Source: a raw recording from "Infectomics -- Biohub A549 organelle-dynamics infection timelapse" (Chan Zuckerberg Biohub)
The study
Live A549 human lung adenocarcinoma cells carrying fluorescent reporters are filmed on a light-sheet and label-free microscope, uninfected or infected with Zika virus (MOI 5), as a collection on organelle dynamics during infection.

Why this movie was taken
It is one of six uninfected control fields (well A2; no virus or vehicle added), for comparison with 30 Zika fields. Left panel: fluorescence, green = TOMM20 (mitochondria), magenta = pAL17 (viral infection reporter). From general knowledge, not the record, flavivirus sensors of this kind are anchored in the endoplasmic reticulum and move into the nucleus once cut by the viral protease. Right panel: label-free phase of the same field, one plane; not recorded in frame 2. 61 frames, 30 min apart, from 5 h to 35 h after the other wells were infected; 0.227 µm per pixel. Fluorescence is a projection that may not span the whole cell depth, shown with gamma 0.7 and fixed contrast; the brightest parts can saturate. Bleaching, drift and focus are uncorrected. Fields of one well may overlap. The field was not chosen for what it shows and may be uneventful.

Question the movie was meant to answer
Without virus, how do the mitochondria, the reporter's brightness and location, and the cells' shape and number behave over 30 h?

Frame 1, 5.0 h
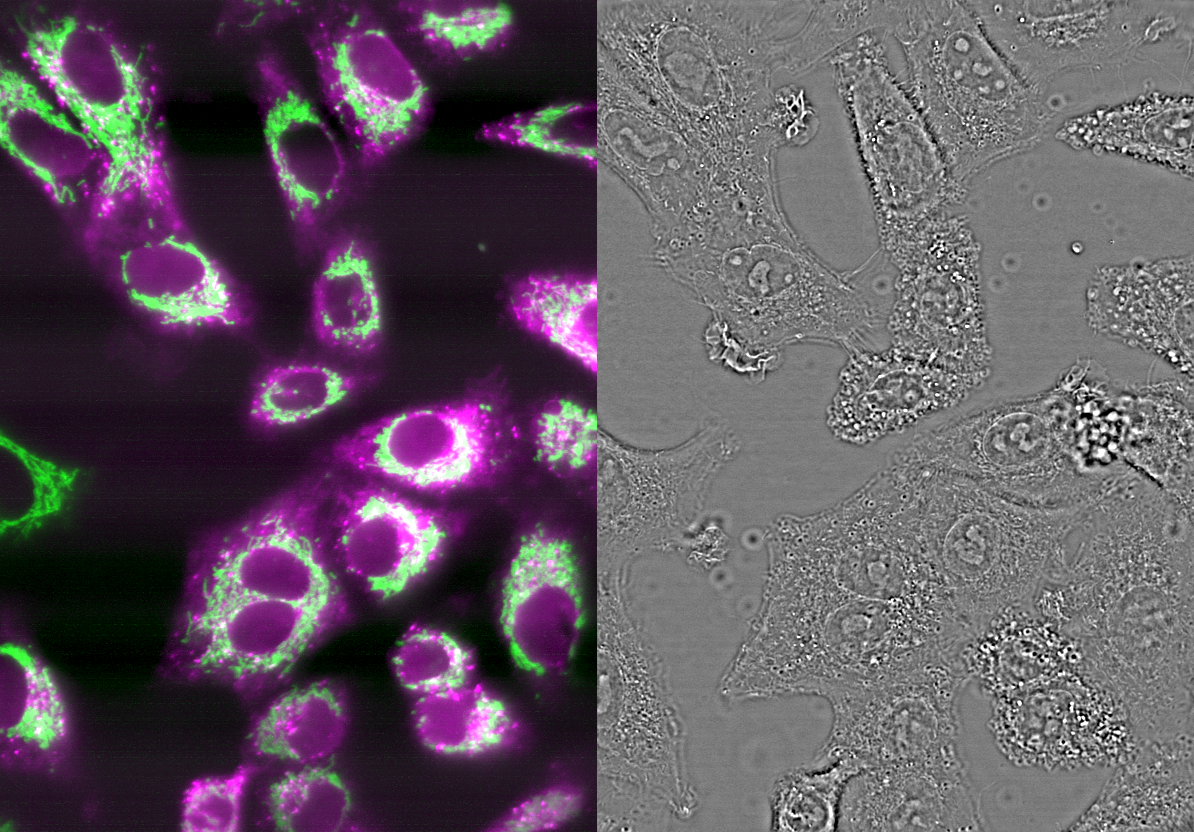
These A549 cells are lung adenocarcinoma epithelium, growing as a sub-confluent sheet with open ground still to fill. TOMM20, a receptor of the mitochondrial outer-membrane import complex, outlines mitochondria that normally fuse, divide and travel along microtubules. pAL17 should sit on the ER and move into the nucleus only if viral protease cuts it. With no virus here, the field tests how far both markers and the cells drift through growth, division and repeated imaging alone.

At 5 h most cells look healthy: they are flat and spread, with smooth oval nuclei and clear nucleoli in phase. Their mitochondria crowd around the nucleus as threads and short rods, often thicker on one side, and sparse toward the thin margins. Two nuclei share one mitochondrial surround and apparently one cytoplasm, so this cell is probably binucleate. A few smaller, granular cells, including a touching pair, are less spread; the pair may be recent daughters.

pAL17 is strongest in perinuclear cytoplasm and puncta, and varies widely between cells; one cell at the field's edge has almost none, probably reflecting unequal expression. Nuclei carry a weaker, even signal, which could be reporter inside or ER above and below them in the projection. Nuclear signal alone therefore cannot mean infection.

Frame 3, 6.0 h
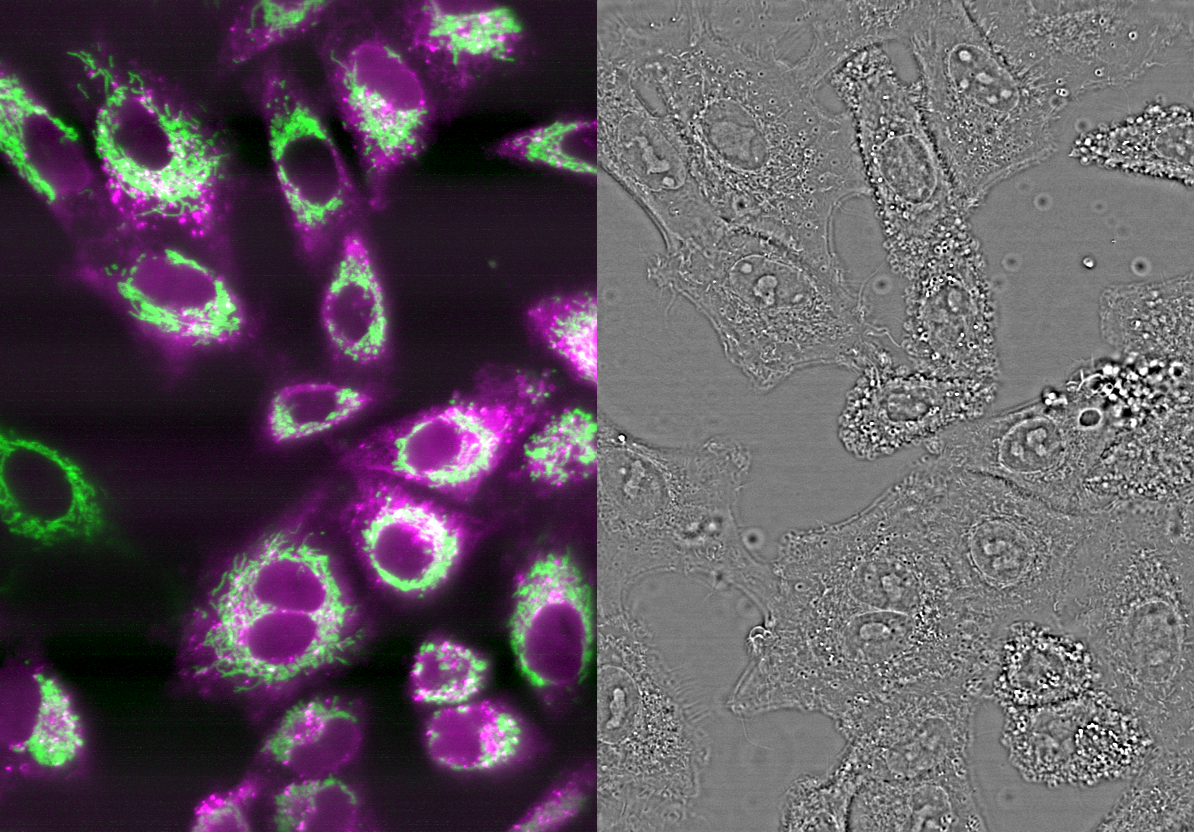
The cells are crawling and rearranging their organelles, and none divides in the hour. Beyond the slight common drift of the field, the upper-left cell moves most: its nucleus and mitochondria advance toward the neighbour below, while a few long mitochondrial threads trail behind. That cell changes from a stretched mitochondrial band to a broad ring, as expected if microtubule motors and the moving nucleus reposition the organelles. The nearly pAL17-negative cell at the edge has moved further into view, and its mitochondria look ordinary.

In the cell above and beside the binucleate one, mitochondria spread from one side of the nucleus to a nearly complete ring. The two nuclei remain in one mitochondrial surround, now flattened together, which strengthens the binucleate reading. The granular pair stays compact and separate. Beside the bright edge cell, a bubbly, refractile mass already present at 5 h spreads wider; it is probably a dying cell or its remains, so death cannot be excluded.

pAL17 stays mostly cytoplasmic. The brightest cell's perinuclear signal saturates less, which could be bleaching or the ER spreading out. A brighter patch over one nucleus is probably overlying ER, since no virus is present.

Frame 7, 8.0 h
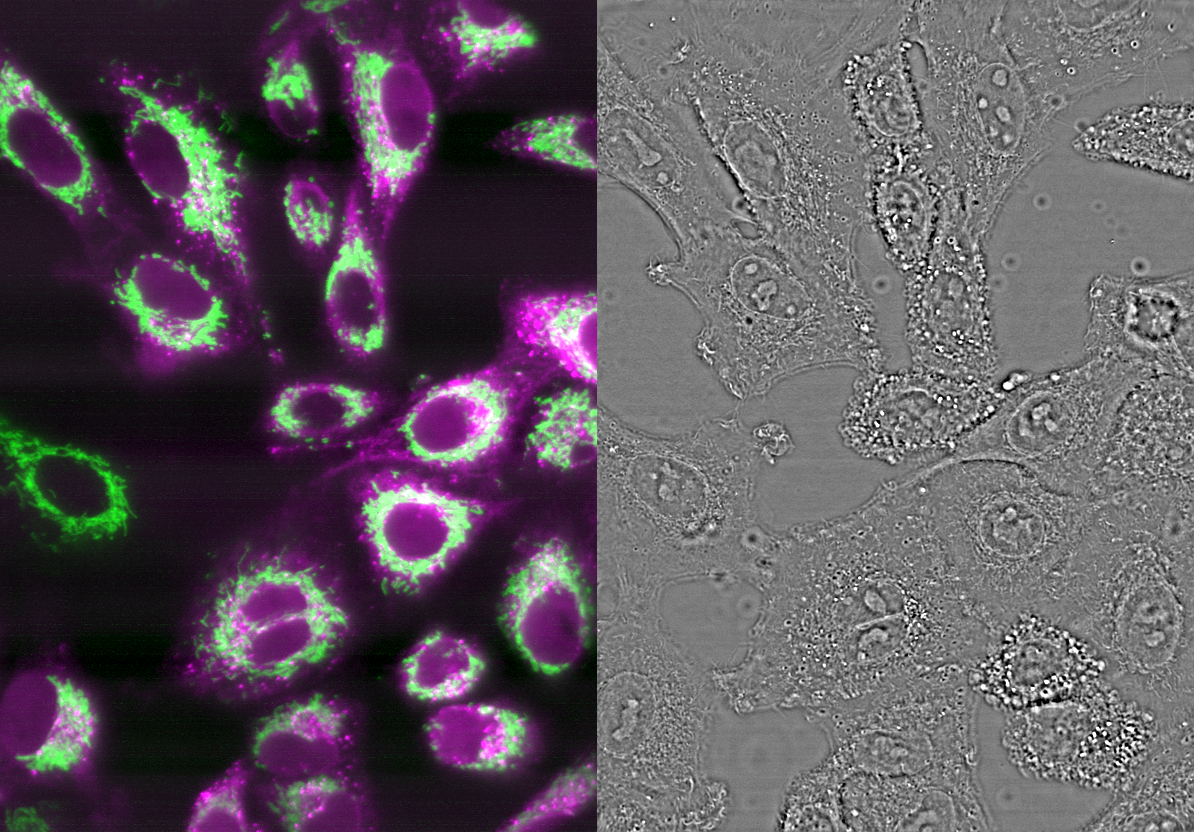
The sheet gains a cell: the elongated granular cell near the top divides. It is still spread at 6.5 h, but by 7.0 h it has rounded up, held by fine retraction fibres that probably guide its respreading. Its TOMM20 network is then short, scattered pieces, consistent with the mitotic mitochondrial fission known from other cells, though the projection may miss part of the taller cell. By 7.5 h two daughters lie end to end, each with mitochondria, and by 8.0 h they are spreading while still touching. pAL17 also reaches both, with no strong nuclear accumulation.

Beside the bright edge cell, the bubbly mass shrinks into a compact body carrying TOMM20 and pAL17 at 6.5 to 7.0 h, then lies over or in that cell. Mitochondrial and reporter signal make it a cell or cell remnant rather than debris, probably dying and possibly being engulfed.

Mitochondria and pAL17 now line the gap between the paired nuclei, still within one mitochondrial surround.

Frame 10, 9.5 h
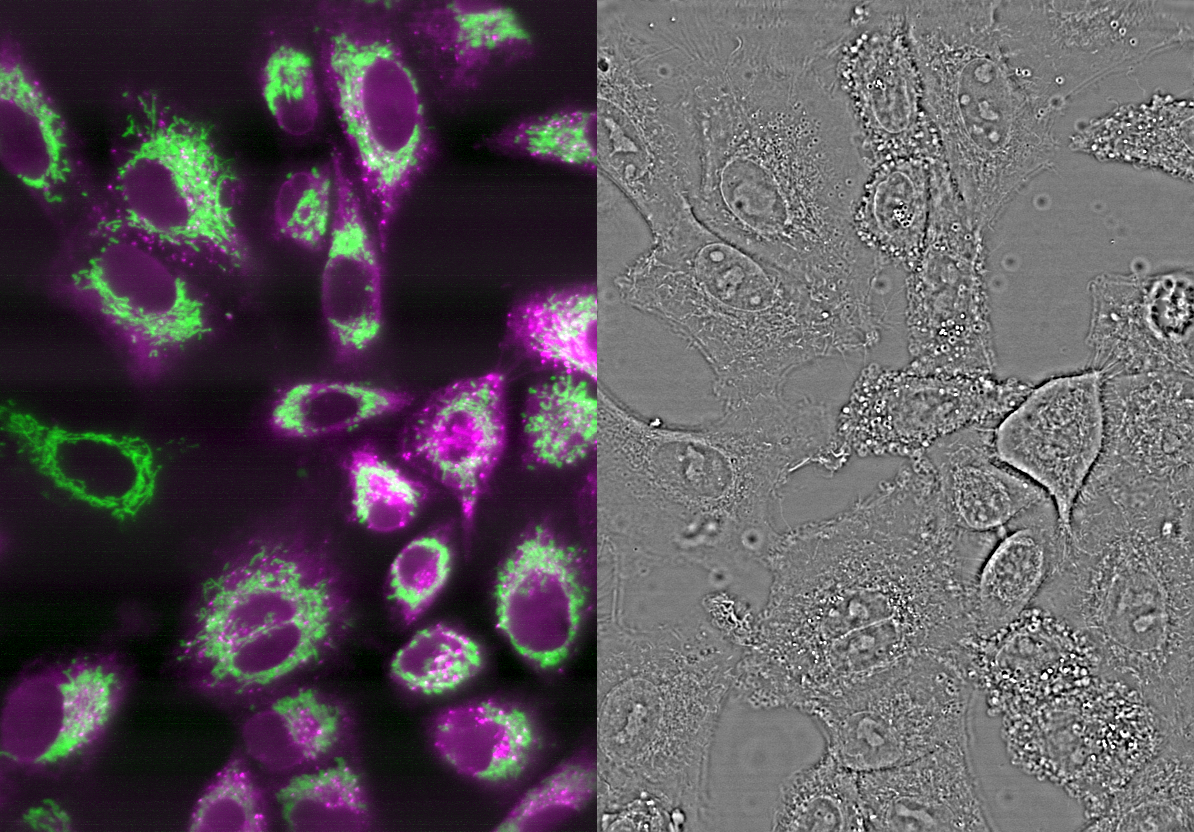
A second cell divides, and its neighbour appears to be entering mitosis. The cell above and beside the binucleate one is flat at 8.5 h, round by 9.0 h and two touching daughters by 9.5 h, so rounding through cleavage takes about an hour or less. While round, it carries short TOMM20 pieces around a clearer centre, probably the spindle and chromosomes; both daughters inherit mitochondria.

The bright neighbour has pulled in to a sharp-edged, pointed shape by 9.5 h. Its nuclear outline and nucleoli are gone, and mitochondria and pAL17 now lie across the former nuclear area. Nuclear-envelope breakdown would explain this, with ER and mitochondria around or over the chromosomes. The new daughters also show strong central pAL17, probably compact ER overlying small nuclei. Mitosis can therefore mimic a nuclear reporter signal without virus.

Mitochondria in the elongated cell below the earlier daughters gather at both nuclear ends, without rounding. The compact body stays with the bright edge cell, its fate unresolved.

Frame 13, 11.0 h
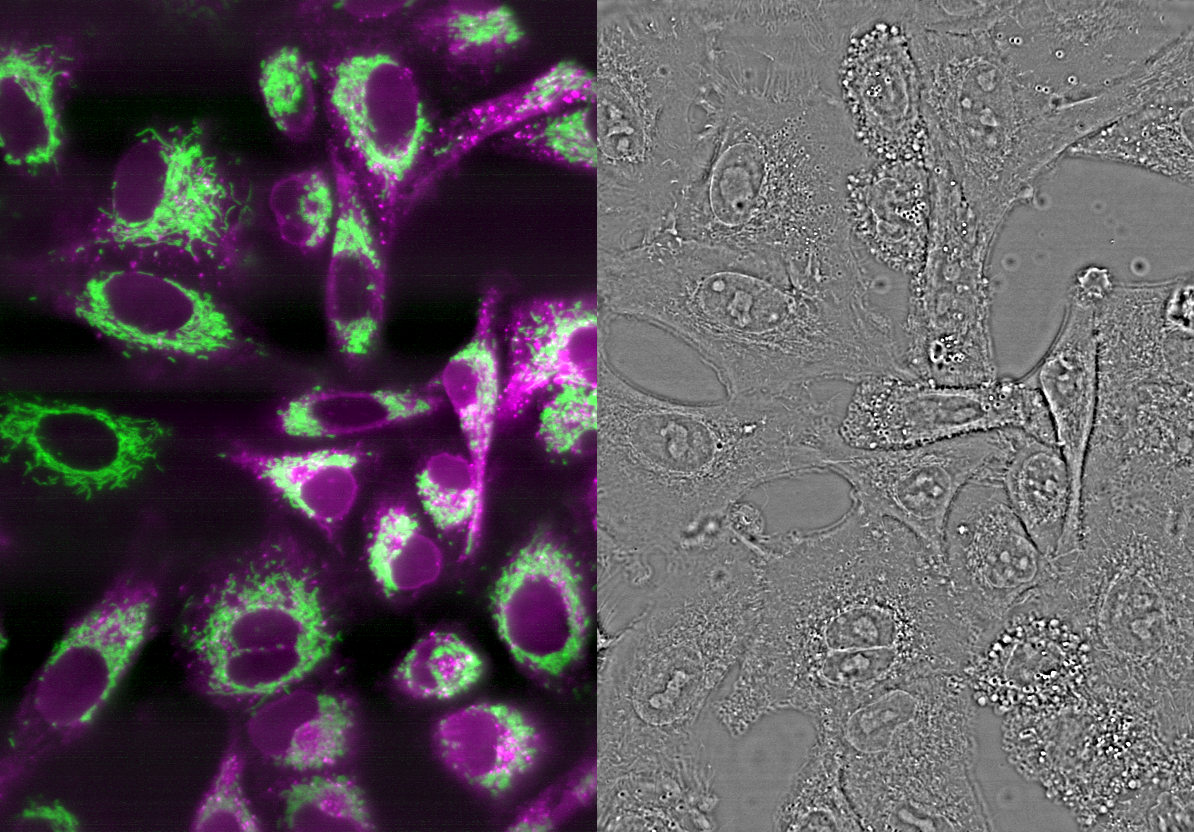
The bright, pointed cell completes the division its lost nuclear outline suggested: by 10.0 h it is two smooth-edged daughters lying side by side. One looks poor in TOMM20 then, but both hold dense networks by 10.5 h, so the shortage was probably mitochondria outside the projection rather than unequal inheritance. By 11.0 h one daughter has stretched into a spindle with long pAL17-bearing processes, while its sister stays compact, so respreading is much less uniform than cleavage.

The daughters of the previous division flatten too, one sending out a tapered process. In three of the four daughters mitochondria now cap one side of the nucleus, perhaps gathered around a re-established microtubule centre. The patchy pAL17 over new nuclei gives way to an even nuclear signal with a faint rim, as expected for reporter in ER continuous with the nuclear envelope. The mitotic mimic therefore fades within about an hour.

Mitochondria thin out between the paired nuclei, which remain within one surround.

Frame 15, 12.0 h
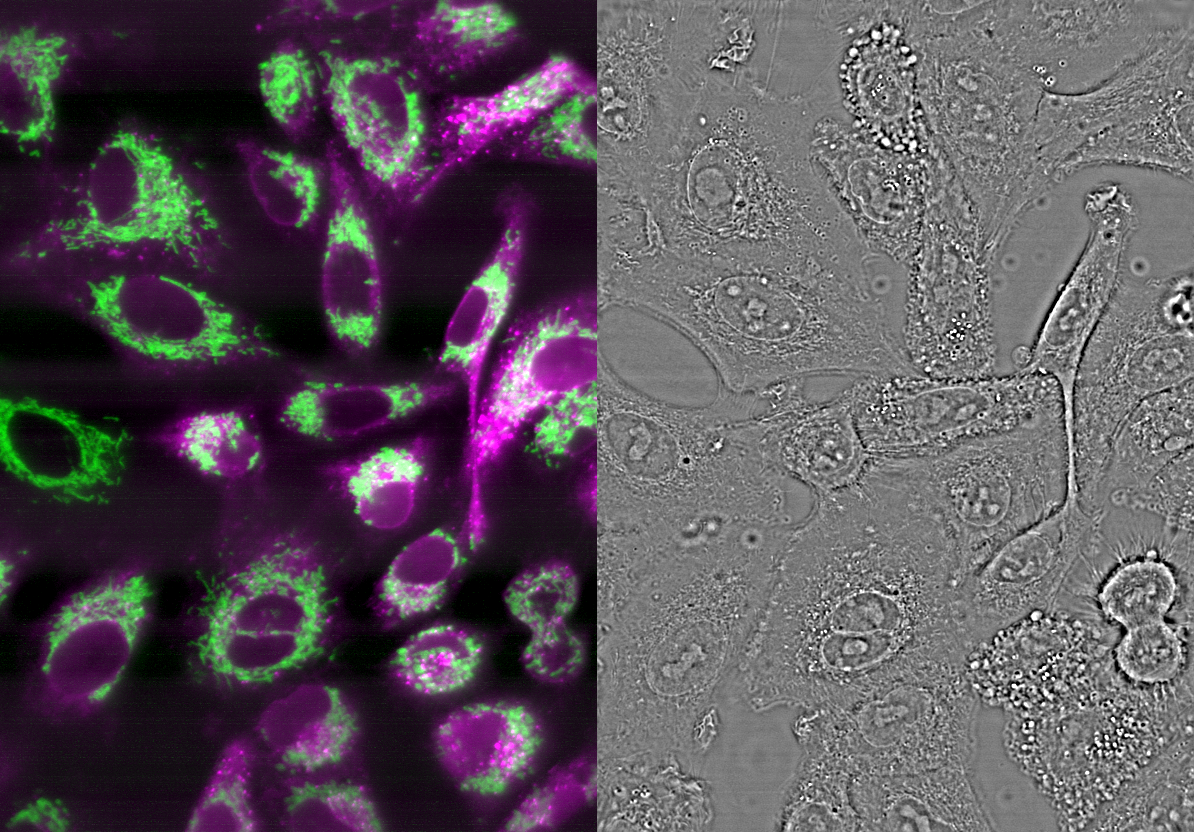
A fourth observed division is splitting the spread cell beside the two granular cells. At 11.5 h a TOMM20 ring still surrounds an apparently intact nucleus; by 12.0 h the cell is a round-lobed dumbbell, its waist probably narrowed by an actomyosin ring. Spindle assembly through anaphase must have fitted into about half an hour, with prophase perhaps already under way, which tightens the earlier "hour or less". Retraction fibres mark the former footprint. Both lobes carry short mitochondria and weak pAL17 without a bright central patch, so the mitotic mimic is not inevitable.

The spindle-shaped daughter migrates into open ground, with a ruffled leading end, probably actin-driven. Its mitochondria withdraw from the lengthening rear process, which keeps pAL17 and reaches toward its probable sister.

The two daughters of the second division separate: one crawls away along the horizontal elongated cell and loses its tapered shape as it compacts. Respreading is therefore reversible, and division is followed by dispersal.

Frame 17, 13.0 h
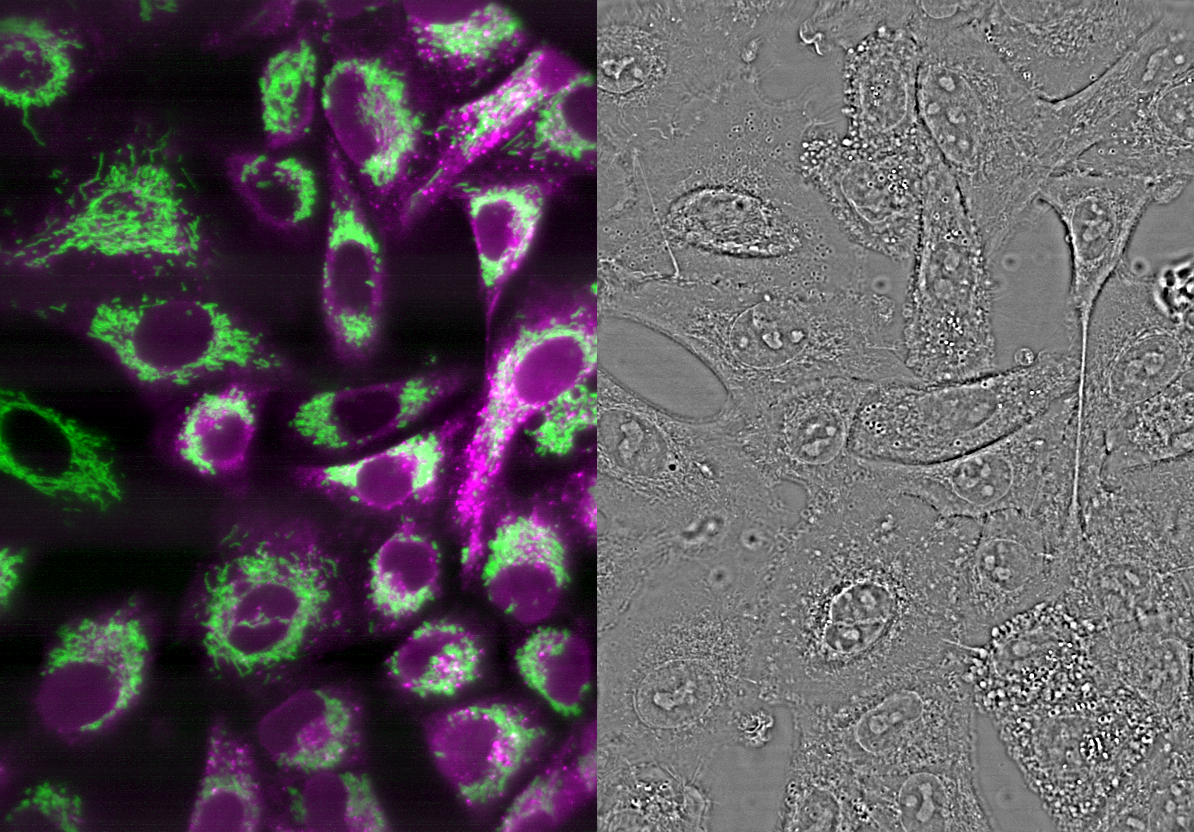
The fourth division finishes, and its daughters respread unusually fast. The dumbbell at 12.0 h has become two flattened cells with re-formed nuclei by 12.5 h, so abscission need not be complete before they readhere. By 13.0 h each carries a dense TOMM20 cap on one side of its nucleus, as in earlier daughters. Their nuclei show even pAL17 without a bright patch.

The spindle-shaped daughter advances to the cells above and broadens into a triangle. Its ruffled tip has become a wide edge touching them, and mitochondria now surround much of its nucleus, but its rear remains a long, thin tether. Forward protrusion has probably outpaced rear detachment.

The second division's daughters flatten again, one stretching along the horizontal cell.

In the upper-left cell mitochondria spread across the nucleus, whose phase outline sharpens as its nucleoli become obscure. The cell stays spread and its mitochondria long, so this could be early mitosis or simply overlying mitochondria and a change of focus.

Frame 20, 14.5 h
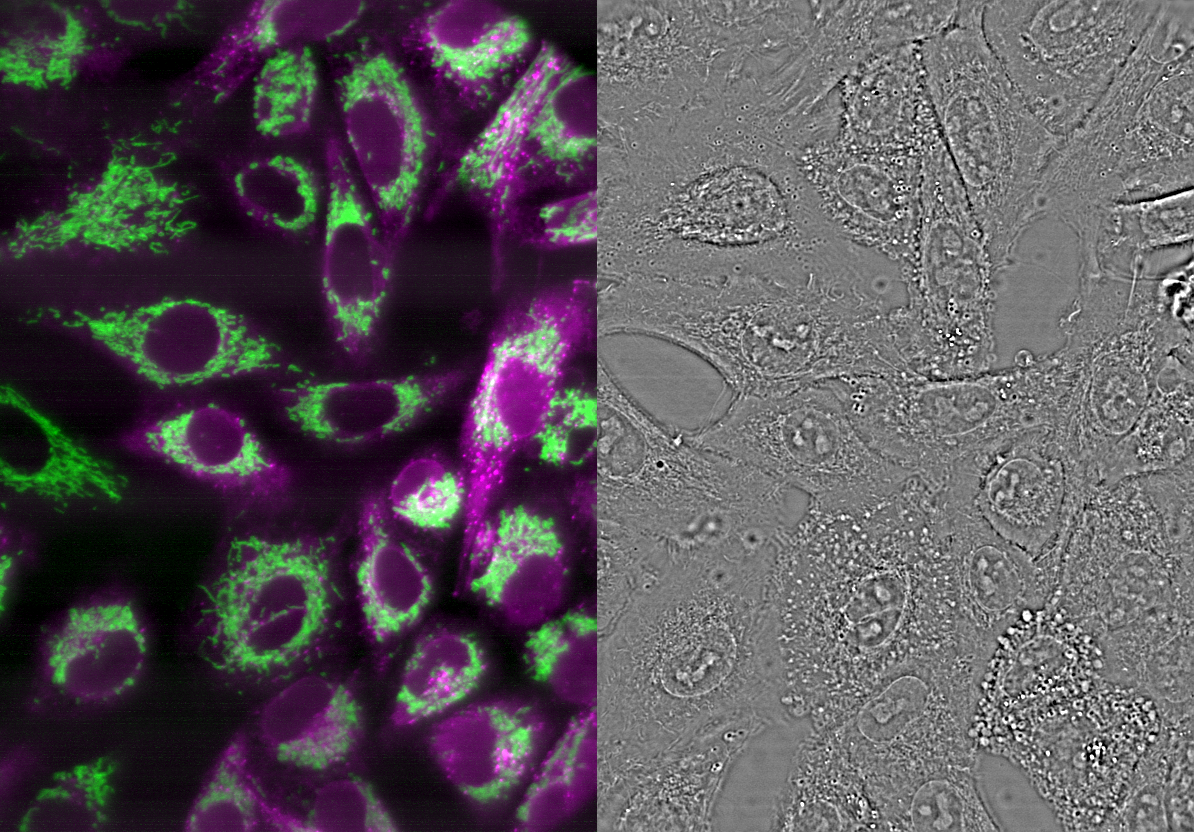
The cells are respreading and moving, with no new division. The former spindle-shaped daughter crawls almost out of the field; its long tether thins by 13.5 h, and by 14.0 h most of its length is gone, leaving only a short thread, roughly 10 to 20 µm, trailing behind the cell. Its rear has therefore largely released, probably through loss of adhesion and actomyosin contraction, as the earlier lag predicted. Neighbouring thin margins now border a smaller open gap where it had been.

The second-division daughter beside the horizontal cell pulls in again and moves away. By 14.5 h it is compact, its mitochondria packed on one side of an intact nucleus around a pAL17-rich centre, possibly dense ER or Golgi-region reporter. The intact nucleus argues against another mitosis. The horizontal cell itself flattens, its sharp edge softening as mitochondria from its two caps extend around the nucleus.

The upper-left cell stays spread with its nucleus intact and a nucleolus visible, so overlying mitochondria now explain its 13.0 h appearance better than mitosis. Refractile granules become more obvious around the paired nuclei, perhaps lipid droplets or endosomes coming into focus.

